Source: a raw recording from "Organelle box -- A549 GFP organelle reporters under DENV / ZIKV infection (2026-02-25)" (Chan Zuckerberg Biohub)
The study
Live A549 human lung adenocarcinoma cells, each well carrying one GFP-tagged organelle marker (EDC4, MAP1LC3B, NCLN, ATP1B3 or GOLGA2), were imaged in 3D every 6 h on a spinning-disk confocal in two uninfected wells, a Dengue-virus well and a Zika-virus well.

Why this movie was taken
It is one uninfected control field (well B1) of 18 control fields with this marker, for comparison with 9 Dengue and 9 Zika fields. Left panel: GFP-tagged EDC4, a P-body marker, as the archive's maximum projection, which may not span the cells' whole depth; gamma 0.7, fixed contrast, brightest parts can saturate. Right panel: label-free phase of the same field, one plane, reconstructed from brightfield. Scale 0.352 µm per pixel. Only 4 frames, at 0, 6, 12 and 18 h after the first frame, so cells can move, divide or detach unseen between frames. No virus was added to this well. No correction for bleaching, drift or focus was added. Fields of one well may overlap and are not independent replicates. The field was not chosen for what it shows and may be uneventful.

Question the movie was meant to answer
Without virus, how is the EDC4-GFP signal distributed within and between cells, and do it, cell shape or cell number change over 18 h?

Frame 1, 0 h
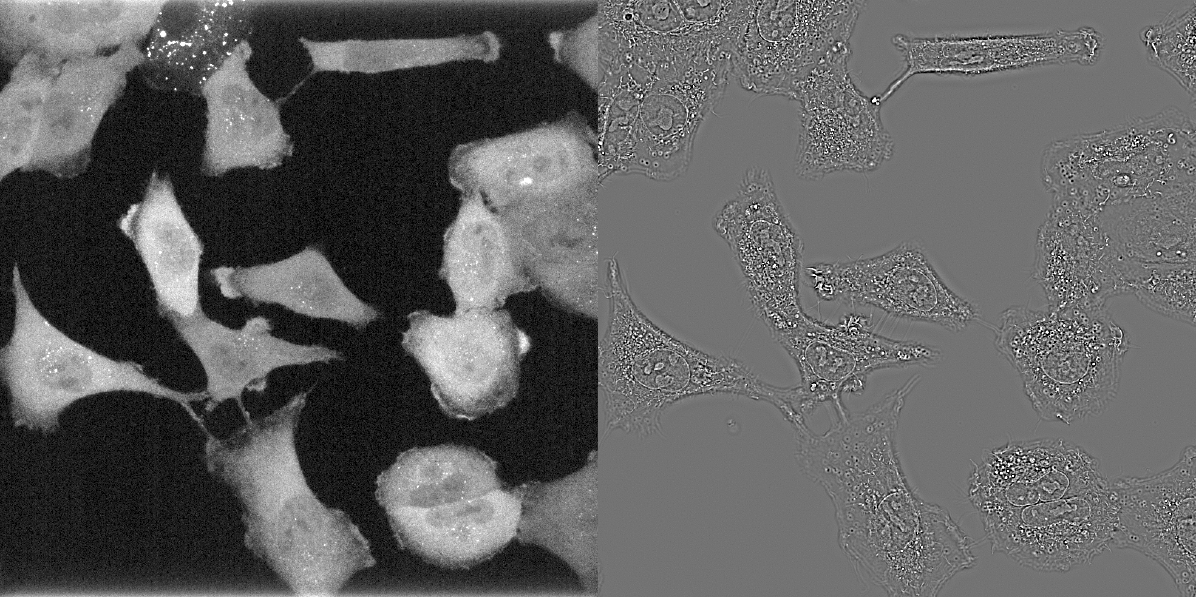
These A549 lung carcinoma cells carry GFP on EDC4, a scaffold that helps the decapping enzyme DCP2 and its activator DCP1A work on mRNA. Decapping exposes transcripts to 5′–3′ decay by XRN1. In other work, EDC4 exchanges between a dispersed cytoplasmic pool and P-bodies, membraneless condensates of RNA and protein that depend on the supply of untranslated mRNA. Flaviviruses are reported to disturb P-bodies, so this virus-free field shows how much the marker and the cells vary on their own.

At the start, most EDC4-GFP is dispersed: it fills the cytoplasm, is somewhat weaker over many nuclei, and gathers into only a few small P-body-like puncta per cell. One cell at the upper edge differs sharply, with many bright puncta over a dim cytoplasm. It may have condensed more of its EDC4, through stress or cell state, or may express the tag differently; one frame cannot tell.

The cells are subconfluent, attached and mostly spread, some spindle-shaped with ruffled ends and thin processes reaching neighbours, as expected of motile epithelial cancer cells. Low on the field, two nuclei face each other across a straight boundary in a rounded pair, probably recent daughters, although the division itself was not filmed.

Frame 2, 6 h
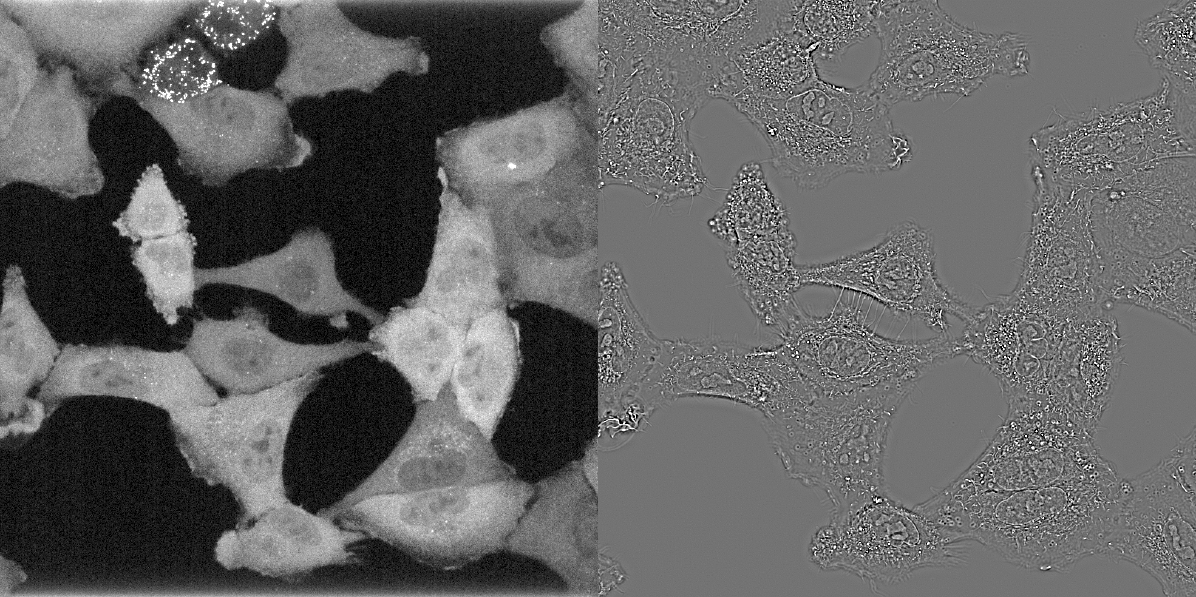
The cells have kept proliferating and crawling, so the gaps between them are narrowing; they now cover about 55% of the field, up from about 44%. Where single bright cells lay in the left-centre and right-centre at 0 h, adjoining pairs with a sharp boundary now sit, so each probably divided within the unfilmed 6 h. The lower pair has flattened and spread, still nucleus beside nucleus, which fits the suggested recent daughters leaving their rounded state. Fine threads still span the gap between two central cells, probably retraction fibres or filopodia.

Two adjacent compact cells at the upper edge now hold many bright EDC4 puncta over dim cytoplasm, where one was visible. They may be daughters, or a similar neighbour may have entered. In other cells P-bodies dissolve for mitosis and reform around cytokinesis (PMC3534667), so daughters would have had to rebuild these puncta. Either way the condensed state is present again, making a brief stress response less likely. Elsewhere EDC4 stays mostly dispersed, with fewer distinct small puncta than at 0 h, most clearly in two central cells. P-body turnover could explain this, though dimmer GFP and limited projection depth could also hide some. In the lower pair, the dimmer cell carries a cluster of fine spots beside its nucleus, among coarse phase granules.

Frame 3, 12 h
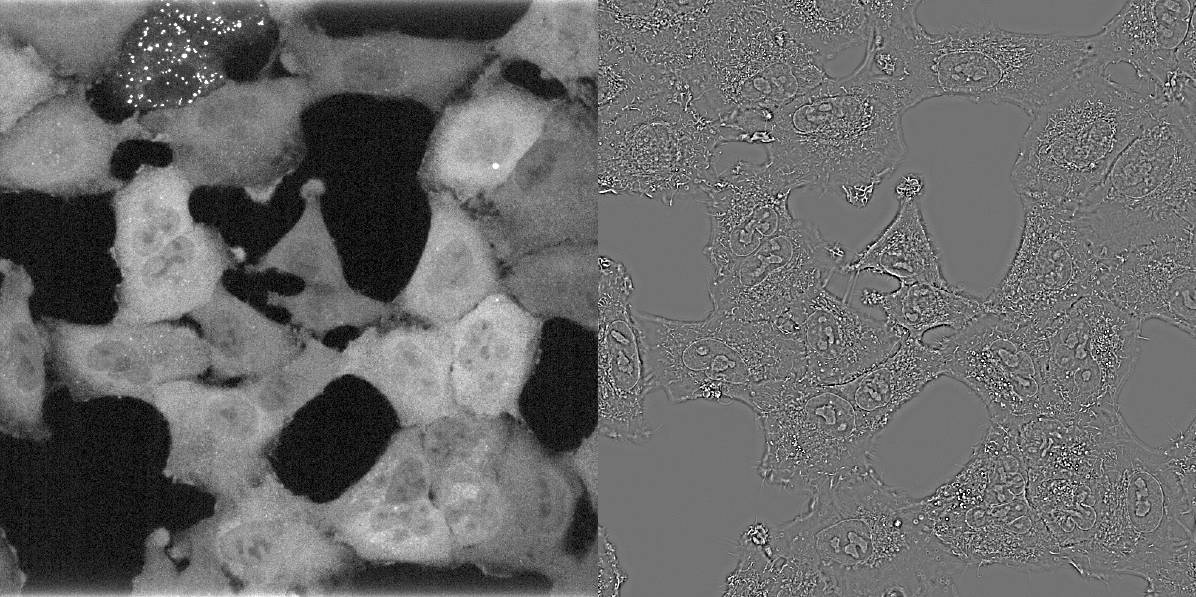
The cells keep multiplying and spreading, drawing the field toward confluence, with about 69% of it now covered. The left-centre pair, compact and ruffled at 6 h, has flattened side by side, its nuclei close together with signal-poor patches that match nucleoli. This supports the idea of daughters spreading after division. Their footprint has roughly doubled and their EDC4-GFP is about 13% dimmer. The rest of the field has dimmed too, by about 7%, so spreading and bleaching may both contribute and EDC4 need not have been lost. The dim central cell has withdrawn its long process, and two similarly dim, small cells now lie there, suggesting another unfilmed division. The upper one ends in a ruffled tip, as a motile cell would. Only a few of the fine threads below remain.

The condensed EDC4 state persists at the upper edge: bright puncta now spread across a broader cell over dim cytoplasm, while neighbours stay mostly dispersed. That contrast across three time points favours a stable difference in cell state or tag expression. A third pattern is now clear low on the field, where adjoining cells gather EDC4-GFP into soft patches and spots beside their nuclei. One bright punctum also remains in an upper-right cell and lies on a single phase-bright granule. That fits a dense aggregate or vesicle better than a P-body.

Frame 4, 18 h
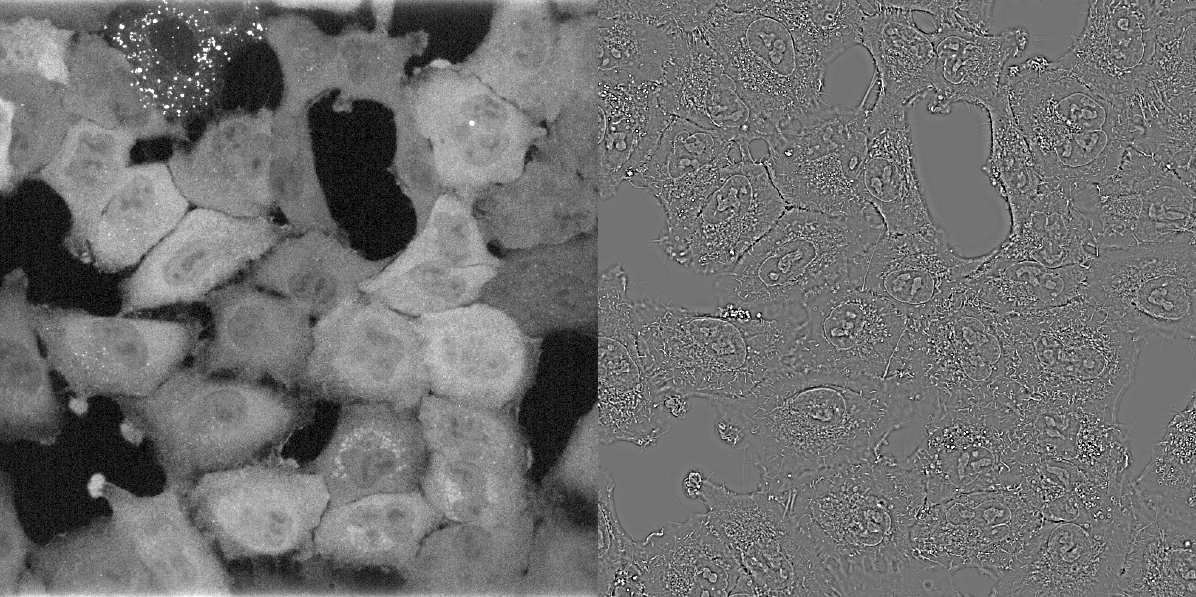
The cells have largely closed the sheet by dividing, spreading and crawling, and cover about 81% of the field. The left-centre pair now appears as two elongated neighbours with a sharp boundary, and the central cell with the ruffled tip no longer stands out; flattened cells now fill its place. Right of centre, a single cell appears replaced by two with a sharp boundary, probably another unfilmed division.

EDC4 remains mostly dispersed, but the perinuclear pattern has sharpened low on the field. One dim cell carries a ring of soft-edged spots around its nucleus, and at least two neighbours hold soft patches beside theirs. The ringed cell is probably the dimmer of the lower pair, which already had such a cluster at 6 h. Coarse phase granules overlap only part of the ring, so these could be tagged EDC4 in P-bodies or signal from vesicles such as lysosomes; colocalisation with DCP1A would be needed to tell. The upper-edge cell still carries many bright puncta, which leave its nucleus largely clear, as cytoplasmic condensates should. Those puncta match no phase granules, whereas the persistent upper-right punctum again sits on one, now against a notched or double nucleus. It is therefore probably a different kind of body.

Without virus, then, EDC4 patterns differ strongly between cells and can persist for 18 h while growth and crowding reshape cells. A few punctate cells in an infected well would not by themselves indicate infection.

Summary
EDC4 supports mRNA decapping and, in other work, exchanges between cytoplasm and P-bodies, condensates that depend on untranslated mRNA. In these uninfected A549 cells, most EDC4-GFP stayed dispersed with few small puncta, while a minority state put it into many bright puncta. At 0 h, about 20 spread or spindle-shaped cells left wide gaps, and one upper-edge cell was strongly punctate. By 6 h, adjoining pairs had replaced single bright cells, suggesting unfilmed divisions, two neighbouring cells were punctate, and small puncta elsewhere were less distinct. By 12 h, the left-centre pair had flattened and dimmed, through spreading, bleaching or both, and soft perinuclear patches had appeared in adjoining low cells. By 18 h, about 35 cells nearly closed the sheet, and one low cell showed a perinuclear ring of soft spots beside neighbours with patches. Punctate cells were present at the upper edge throughout. Division, spreading and crawling thus reshaped the population, while the main EDC4 pattern remained dispersed.

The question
The movie answers this partly. Distribution is clear: all four frames show mostly dispersed EDC4-GFP, differing in brightness between cells, plus a strongly punctate state at the upper edge and, later, perinuclear spots low on the field. Cells became more crowded, covering about 44, 55, 69 and 81% of the field in turn, and long processes gave way to broader contacts. Visible cell number rose, with pairs at 6 and 18 h supporting division, but migration across the field edge also contributes unknown gains and losses. Distinct small puncta outside the punctate cells declined after 0 h toward the noise level, as they did in three other uninfected fields, while typical GFP brightness fell by about a fifth. Focus, projection depth and bleaching could contribute, so real P-body loss and total EDC4 cannot be judged, and 6 h gaps prevent secure tracking. Those three fields held no comparable strongly punctate cell, so the state looks uncommon, but its frequency remains unknown.

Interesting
1. The punctate state may be inherited. Two neighbours at 6 h could be daughters sharing stalled mRNA metabolism or unusual tag expression, though entry from outside is possible. Other work found that P-bodies dissolve for mitosis and that daughters keep no memory of their number (PMC3534667), so a lasting cell state, not the bodies, would have to be passed on. In one Dengue-well field, a similar cell rounded up with mostly dispersed EDC4, and punctate cytoplasm was back in the same place 6 h later. Confidence is low for inheritance here, high for the pattern's recurrence. Test by frequent imaging with lineage tracking, DCP1A staining, and cycloheximide, which usually dissolves P-bodies.

2. Some EDC4-GFP may be nuclear. Nucleoli look darker than surrounding nucleoplasm in several cells in every frame, which overlying cytoplasm alone would not easily explain. EDC4 has been found in HeLa nuclei, and GFP-EDC4 in U2OS nuclei, where it aids DNA repair (PMC5840268). It could be full-length EDC4 or a cleaved GFP fragment; confidence is moderate. Test with single optical sections, fractionation and immunoblotting.

3. One upper-right cell keeps a bright, isolated punctum. It looks elongated or double at 0 h, nearly 5 µm long, and compact later, about 2 µm, so bodies may have fused, or one structure may have turned or shrunk. In every frame it sits on a phase-bright granule, which the upper-edge puncta do not, favouring an aggresome, other dense aggregate or vesicle over a P-body. Confidence is moderate that it persists, low on identity. Test by photobleaching recovery and DCP1A, p62, lysosome and centrosome staining.

